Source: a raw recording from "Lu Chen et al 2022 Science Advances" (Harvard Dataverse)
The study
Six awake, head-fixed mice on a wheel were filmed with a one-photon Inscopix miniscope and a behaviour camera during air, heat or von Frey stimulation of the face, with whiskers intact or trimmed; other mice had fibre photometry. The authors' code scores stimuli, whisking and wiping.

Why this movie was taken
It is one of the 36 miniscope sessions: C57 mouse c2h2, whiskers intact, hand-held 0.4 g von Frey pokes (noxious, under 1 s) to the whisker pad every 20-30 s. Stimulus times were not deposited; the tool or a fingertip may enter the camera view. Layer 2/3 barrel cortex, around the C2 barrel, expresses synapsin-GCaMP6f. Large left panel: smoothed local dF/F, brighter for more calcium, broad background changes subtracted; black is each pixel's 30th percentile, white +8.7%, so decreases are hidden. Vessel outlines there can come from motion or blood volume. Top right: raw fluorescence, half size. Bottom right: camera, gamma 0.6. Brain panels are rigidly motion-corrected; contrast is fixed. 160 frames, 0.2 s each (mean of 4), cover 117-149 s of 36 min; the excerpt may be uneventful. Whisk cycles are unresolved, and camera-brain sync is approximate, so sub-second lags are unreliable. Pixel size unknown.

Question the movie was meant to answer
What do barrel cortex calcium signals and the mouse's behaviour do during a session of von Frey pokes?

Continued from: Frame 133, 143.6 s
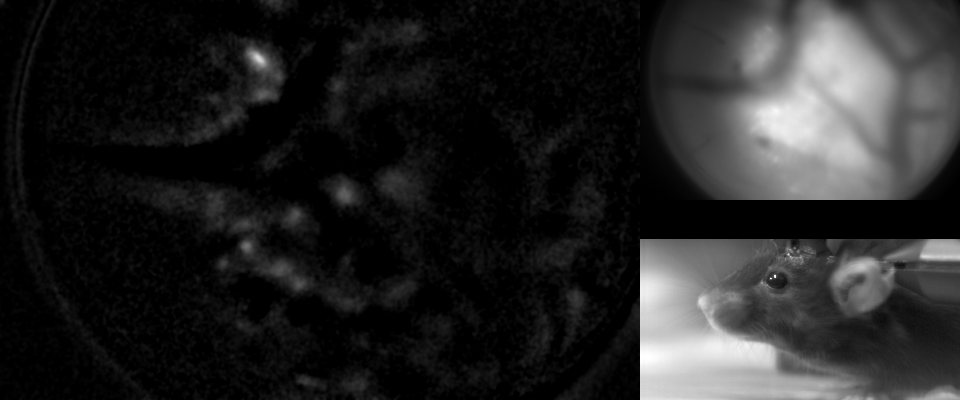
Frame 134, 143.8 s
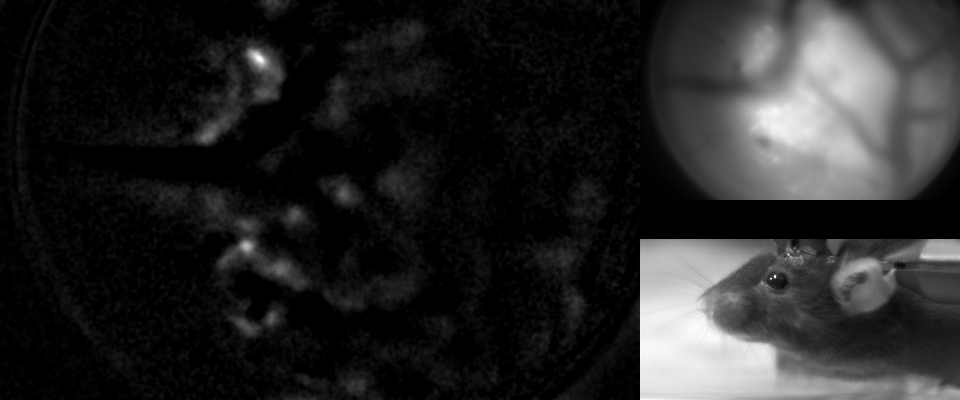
The cortex shows only one possible new recruit over these 0.2 s; much of the change looks like tissue displacement laid over activity already under way. The bright cell in the upper-vessel cluster and the compact central spot persist in place, so their late rises now look more like real calcium signals, although GCaMP6f's slow decay could carry them this long without further spikes.

Below the horizontal vessel, a ring of patches brightens around a dark hollow, while the vessel's upper border sharpens into a streak. Cells firing together by chance would be unlikely to trace these outlines, so a lateral or axial shift is the better explanation for the ring as a whole. Its lower edge includes a spot at the place of a low cell that fired strongly at 132.3 s; a burst is possible there, but the spot must keep rising alone to count.

The mouse keeps its eye open, without a wipe or visible filament contact. Its whiskers now form a clear forward fan, possibly protracted or moving more slowly, but the suddenly bright background also makes them easier to see. Whisking or the continuing run could be what shifts the brain here.

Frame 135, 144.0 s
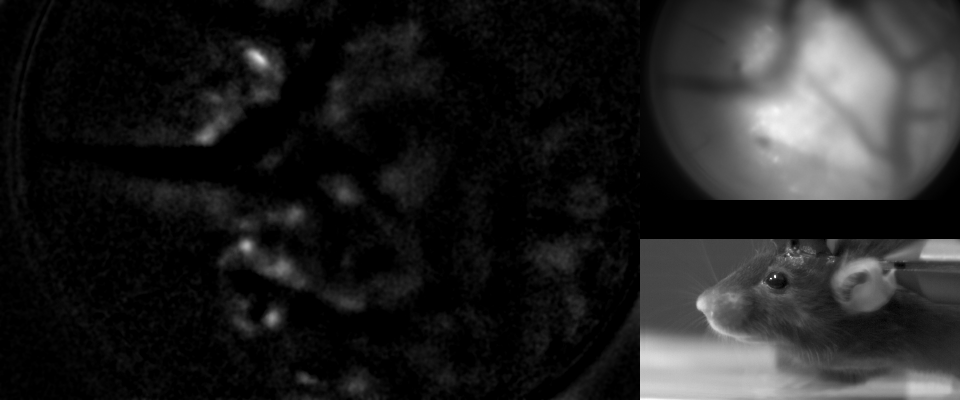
One low cell is probably joining in, while the cortex otherwise carries its existing pattern forward over a brain that is still shifting slightly. The spot on the lower side of the ring around the dark hollow, where a low cell fired strongly at 132.3 s, brightens for the second step running and grows more compact as the ring's opposite side dims. Displacement could exchange brightness in this way, but a fixed, compact spot at a known cell that also gains contrast in raw fluorescence favours new spiking. The bright cell in the upper-vessel cluster and the compact central spot stay fixed and dim only slightly, consistent with continued firing or slow GCaMP6f decay. The brightening below the horizontal vessel and the faint gains in broad patches could be neuropil activity, but are too small and too diffuse to separate from a shift.

The mouse keeps its eye open and snout nearly still, with no filament contact or wipe. As the background darkens, its forward whiskers become faint and a nearly upright one appears above the snout. Lighting alone could change which whiskers are visible, so neither retraction nor a whisk is established.

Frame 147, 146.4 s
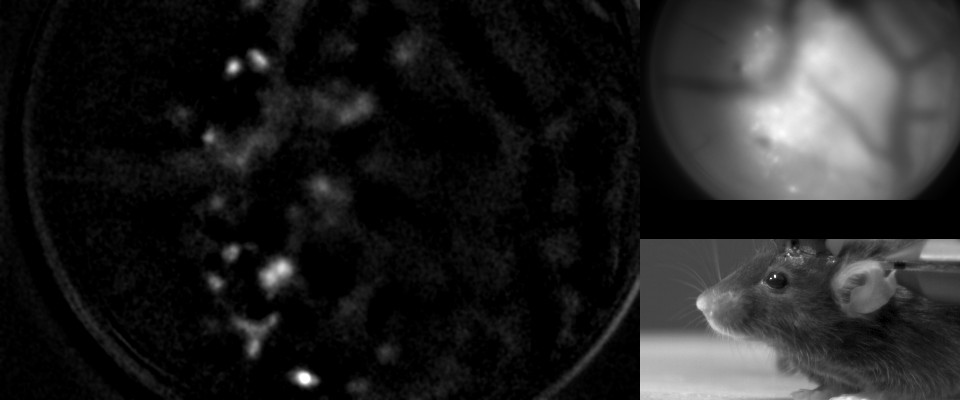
The cortex enters another phase of staggered recruitment as the mouse's run ends, with a few separate neurons firing and no new poke to drive them. The low cell that began to rise at 144.0 s is the brightest by 144.4-144.6 s, then fades over more than a second, as after a burst. A compact cell near the lower rim brightens from 144.4 s and approaches the display limit by about 145.6 s; it also stands out more in raw fluorescence and stays bright, suggesting repeated spiking. A patch in the lower field follows from 145.2 s and persists. In the upper-vessel cluster, the established cell dips and then recovers by 146.0 s as its neighbour rises steeply. Both remain separately visible at 146.4 s, favouring a second neuron over displacement. The compact central spot fades early, probably through calcium clearance.

The mouse slows from about 145 s and is nearly still by 146.0 s, then holds its whiskers in a raised fan. Its eye stays open without a wipe or filament contact, so the change of state, movement or arousal may contribute.

The horizontal vessel's dark band fills in as the run ends, probably through falling blood volume together with some brain displacement, because the lens rim appears too. This makes the new broad patches and the changing outline around the dark hollow poor evidence of firing.

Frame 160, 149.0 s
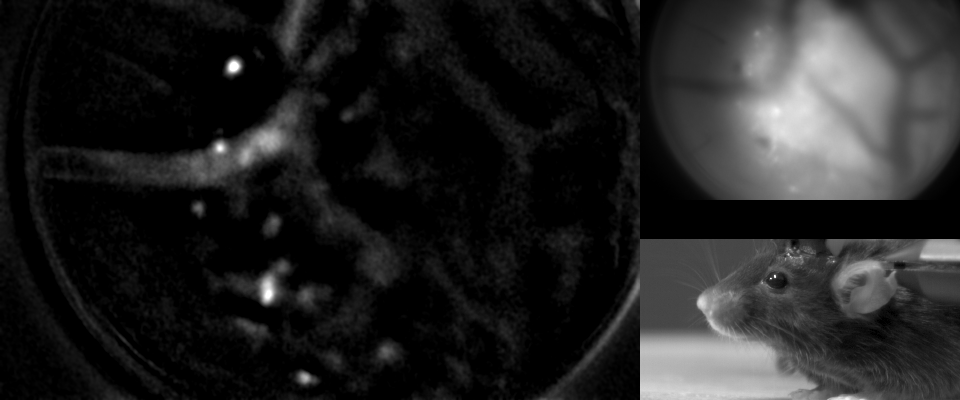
The mouse settles into stillness while a few neurons in its cortex keep taking turns, with no poke to drive them. In the upper-vessel cluster, one of the two adjacent cells brightens to the display limit as the other fades from 146.4 s. The lower patch also resolves into parts: its two original lobes dim as a compact spot just below them appears by 147.2 s and stays near the limit from 147.8 s. Smaller spots rise by 147.2 s and 148.2 s, both fading by the end, and the cell near the lower rim declines, probably as its burst ends.

The horizontal vessel and its branches brighten across their whole width from about 146.5 s and are still brightening near the end. Neurons would not trace that shape. The vessel also looks narrower in raw fluorescence, and the change builds over seconds after the mouse stops, as it did after the stop at 123.8 s. Blood volume falling after the run is therefore the likelier cause, since locomotion dilates cortical arteries in other work [PMC7556878]. An axial shift cannot be excluded and could exaggerate the compact spots' gains, including the spot on the vessel's border, but the strongest cells also stand well above their surroundings in raw fluorescence.

The eye stays open and the whiskers hold their forward fan, so spontaneous activity or arousal is the likelier drive.

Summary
Touch or a noxious poke excites trigeminal afferents, whose signals normally reach layer 2/3 barrel cortex through brainstem, thalamus and layer 4. Spiking there admits calcium and brightens GCaMP6f. Activity stayed sparse and shifted between small groups. The mouse was already running when a filament met its snout at about 119.9 s. By 121.0 s it had closed its eye and begun to lift a forepaw, which was raised beside the jaw at 121.2 s, while two low cells and a cluster beside the upper vessel brightened. Another low cell fired at 123.4 s. The mouse stood still from 123.8 s, and other cells rose one after another from 124.0 to 127.1 s. It ran again from 128.1 s, stroked its face at 130.7-131.1 s, and a row of low cells alternated until about 135 s. Activity then concentrated in the upper-vessel cluster and near the lower rim (136-140 s). A second poke at 140.4-141.6 s ended with a forelimb swipe but brought only modest brightening. Staggered activity resumed from 144.0 s and continued as the mouse stopped at about 146 s. Displacement and blood volume repeatedly altered the map.

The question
The movie answers partly. At the first poke (119.9-121.0 s) the mouse closed its eye and lifted a forepaw, and local calcium rose in some cells. At the second (140.4-141.6 s) its eye stayed open, a forelimb swung up to the face and low cells brightened weakly. Both limb movements came about a second after contact; a pair of facial strokes at 130.7-131.1 s came ten seconds after the first poke. Equally strong or stronger signals appeared without a poke (126.1-127.1, 132.1-132.9, 136.5-139.9 and 146.4-149.0 s), so calcium here does not identify the stimulus. Broad raw brightening followed the first poke and the running onset at 128.1 s, but the local map subtracts it. Two events, both during running and without deposited times, cannot separate touch, nociception, movement and displacement, and decreases are hidden.

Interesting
1. The horizontal vessel darkens during running and brightens in stillness, lagging limb movement by about 1.2 s. After each stop it brightens over roughly three seconds and narrows by about a tenth. Vessels also darken with running in another mouse's session, and weakly in this mouse's other session. Cortical arteries dilate during locomotion in other work [PMC7556878], so blood volume is the likelier cause, though a focus shift tied to running remains possible. Image a calcium-insensitive label and vessel diameter with two-photon microscopy while tracking the wheel.

2. One upper-vessel site is bright at 117.0 and 143.6 s, during running, and its neighbour at 127.1 and 149.0 s, in stillness. Both are visible together at 146.4 s and the neighbour rises about 20% above its surroundings in raw fluorescence, so these are probably distinct neurons with different preferred states. With two bouts of stillness confidence is low, and focus could still contribute. Volumetric two-photon imaging across many running bouts would test this.

3. The eye closed at the first poke but not the second, although a forelimb rose both times. The first contact was at the front of the snout and the second higher on it, so site or force may differ, or eyelid reflexes may habituate apart from limb responses. With two events I am unsure. Deliver randomised, force-measured pokes while recording eyelid muscle activity and paw position.

